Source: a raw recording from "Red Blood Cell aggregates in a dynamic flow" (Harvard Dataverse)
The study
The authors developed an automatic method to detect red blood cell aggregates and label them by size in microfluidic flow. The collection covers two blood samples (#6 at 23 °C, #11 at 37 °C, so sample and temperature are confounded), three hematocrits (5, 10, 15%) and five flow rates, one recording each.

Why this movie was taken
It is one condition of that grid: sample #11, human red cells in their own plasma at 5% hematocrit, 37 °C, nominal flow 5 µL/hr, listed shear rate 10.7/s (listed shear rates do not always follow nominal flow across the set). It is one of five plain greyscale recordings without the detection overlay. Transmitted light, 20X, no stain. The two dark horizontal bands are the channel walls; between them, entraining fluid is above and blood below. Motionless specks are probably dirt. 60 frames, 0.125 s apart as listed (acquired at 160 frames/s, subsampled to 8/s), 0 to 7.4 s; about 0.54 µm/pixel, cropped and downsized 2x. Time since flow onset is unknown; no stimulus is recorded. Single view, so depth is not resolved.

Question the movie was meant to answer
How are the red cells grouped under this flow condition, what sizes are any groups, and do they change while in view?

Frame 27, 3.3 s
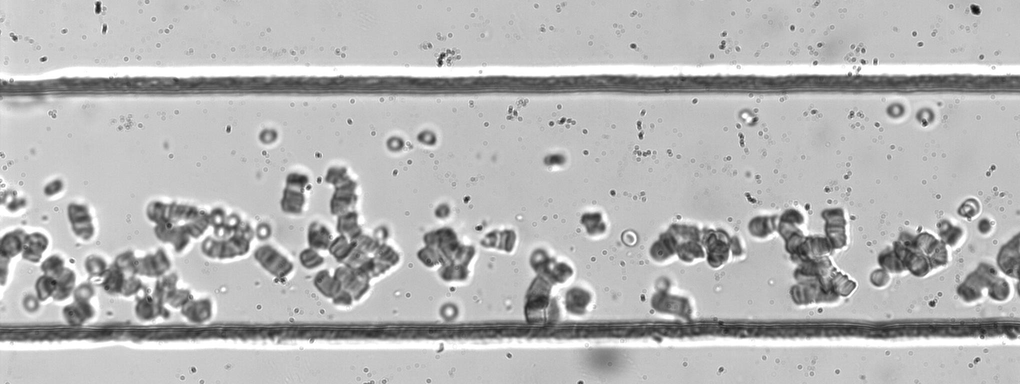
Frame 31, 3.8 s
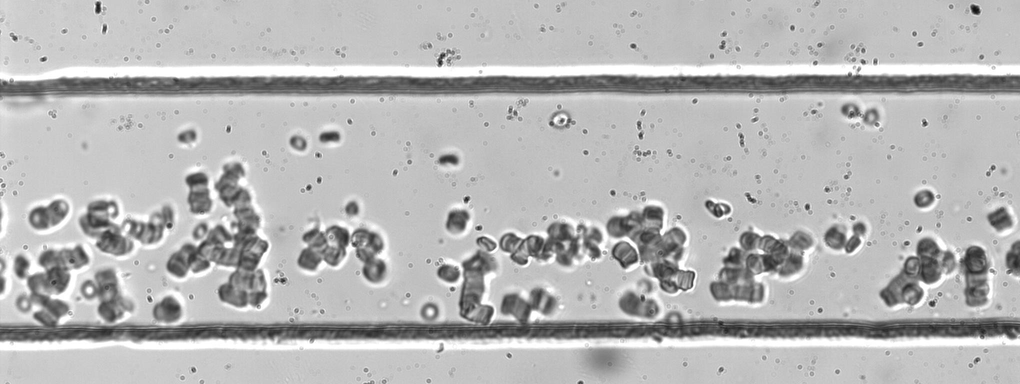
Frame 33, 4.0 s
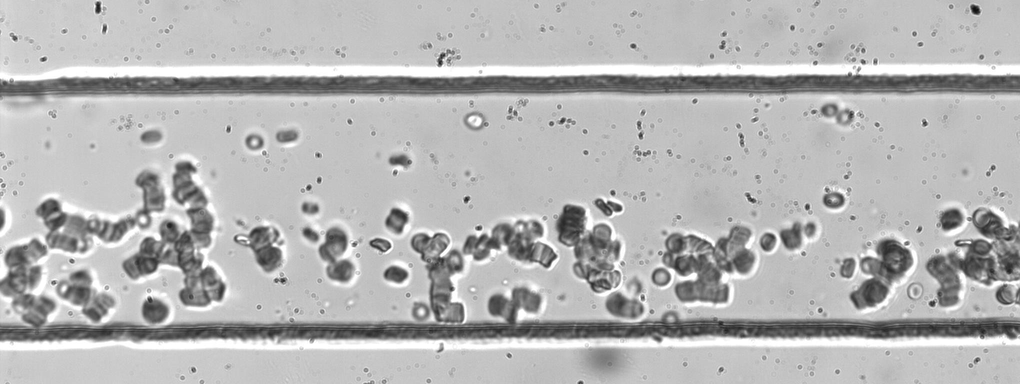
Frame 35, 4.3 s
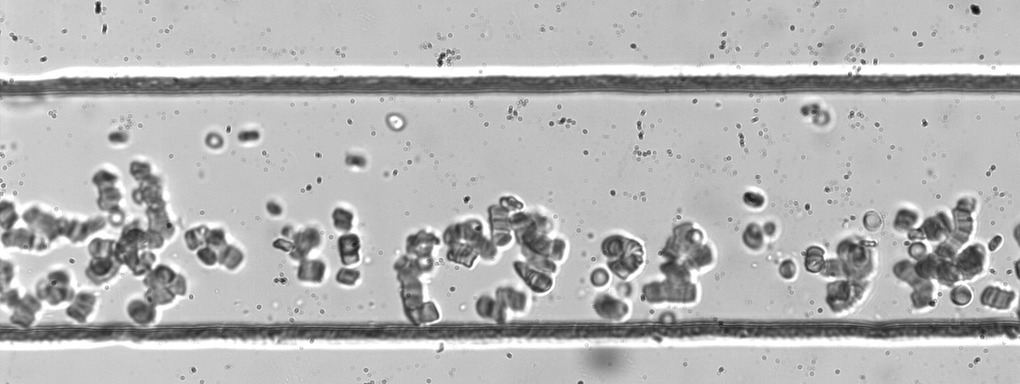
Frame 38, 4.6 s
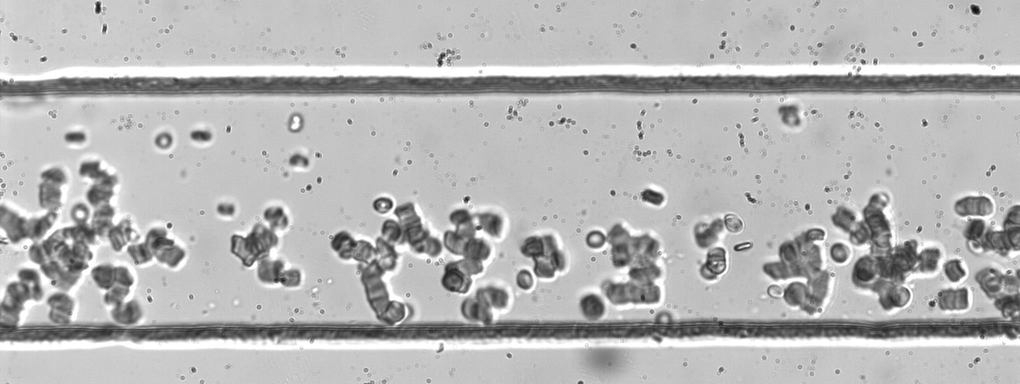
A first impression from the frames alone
Two isolated cells approach, overlap and then stay within about a cell diameter of each other: a candidate clean capture event. Seen: at 2.9 s two discs travel one behind the other with clear fluid between them. The gap shrinks through 3.3 and 3.8 s, and they touch in projection by about 4.1-4.3 s. They then look overlapped (4.6-5.0 s), lie side by side as two rings (5.6-6.0 s), and look like one darker body by about 6.8 s. A faster disc crosses the site at 6.5-6.8 s and goes on alone. Inference: two cells merely passing at different depths should separate again after overlapping, whereas this pair seems to stay together for about 3 s, as a tumbling, sliding or face-to-face doublet would. The notes leave capture unproven because crowding obscures contacts; here there are no neighbours. If the entraining fluid contains little plasma protein, a lasting bond there would be especially informative.

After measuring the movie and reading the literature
Two lone red cells meet and stay together
In one recording, one pair of single red blood cells near the far wall of a microchannel catch up, touch, turn about each other and are still together when the recording ends about three seconds later, instead of sliding past; a sticky bond is the likely but untested cause.

Red cells clump in plasma at low shear, but the moment two free cells join is usually hidden by crowding. Here two lone cells near the far wall were said to meet and stay together. What is missing comes first: no one pulled this pair apart, depth is unresolved, there is no plasma-free control, and there is one event (1 of 1 isolated contact, in 1 of 5 movies). Adhesion is therefore inferred.

The meeting itself is real. Two-ring fits (tiles) show the trailing cell starting 39 px behind, closing at a rate set by its small lateral offset (about 3.4/s), and touching in projection at frame 35. It swings past its partner and ends ahead of it, yet the centres never lie more than about one cell diameter apart up to frame 60. This is secure to frame 50, where refits from several starting points agree. Frames 39-41 are ambiguous, so the sense of the turn there rests on continuity. After frame 51 the pair merges into one blurred body. One ring fits it worse than it fits lone cells, which favours two cells, but one tilted lone cell also mimicked two rings, and total darkness falls below the sum of the two cells. The later turn to about 264 degrees and the 3 um spacing are thus readings, not proof of stacking.

Could projection or sampling have made this? Overlap at different depths would end in separation. Because the flow slows late, I compared by distance travelled: a mirror-image pass would leave the cells 28 px apart at frame 50 and at least 38 px at the end. They are 12 px apart, then within about 3 px along the flow. A third cell in different focus passes through and leaves. In the 10 uL/hr movie another lone pair approaches to 26 px, never touches, and retreats to 93 px. That pair is both a contrast and a warning: fluid forces alone can turn close pairs around.

Best explanation, about 60%: collision followed by an adherent, tumbling two-cell aggregate. The main rival, about 28%, is a non-adhesive close orbit near a wall in a dying flow.

The claimed special interest, bonding without plasma protein, is weak. The sister paper names PBS as the entraining fluid and calls diffusion minimal, but slow cells near a wall give protein time to spread (inference). That paper, PMC6053157, already says aggregates form and break here without systematic study, and pair aggregation is known from optical tweezers. What is left as new is one isolated pair followed from approach to persistence. The 2017 paper could not be read. The 160 frames/s originals would be the next test.

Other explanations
1) Non-adhesive near-contact orbit or long residence near a wall, about 0.28. For: near-touching spheres in shear have closed orbits (established knowledge); Q10 reversal; slowing flow. Against: cells arrived from 38 px apart, and ideal closed orbits cannot be entered from afar; separation does not reopen. Not excluded for deformable discs near walls.
2) Chance overlap at different depths, about 0.05. Against: no separation, same focus signature, unlike the true passer.
3) One cell lost, or identities confused, at f53-55 when the third cell crosses, about 0.05. Against: passer size and signal unchanged, final body larger and poorly fitted by one ring. For: lone-cell D is almost as dark, and one tilted lone cell mimicked two rings. This would not remove the non-separation to f50.
4) Duplicated frames or display artefact, about 0.02: frame differences are all non-zero, static specks stay put.

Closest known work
Nearest opened: PMC6053157 (passages): same group, device type and sample number; states that aggregates form and break in this flow. Left as new: only the frame-by-frame track of one isolated pair from approach to persistence, with a non-contact pair for contrast.
PMC7602533 (opened, passages): spontaneous RBC pair aggregation force by optical tweezers; same two-cell scale, but trapped rather than meeting in flow.
PMC8113559 (opened, passages): 2D simulation with depletion and hydrodynamic forces; no experimental pair track.
PMC5355999 (opened, passages): aggregating versus PBS suspensions in a bifurcation, size statistics only.
PMC5554189, PMC9938206 (openings only, not opened): rouleau contact shape; fibrinogen-mediated adhesion by AFM.
From memory, untested: RBC doublet simulations; swapping trajectories near walls.

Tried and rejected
Integrated darkness as a cell count: changes with focus and tilt, and lone cell D reads 17-21k. Final ring spacing as proof of stacking: a tilted lone cell can mimic it. Automatic pair survey: missed a pair seen by eye. Time-based persistence: replaced by distance travelled because the flow slows. Two last literature searches were refused, limit reached.

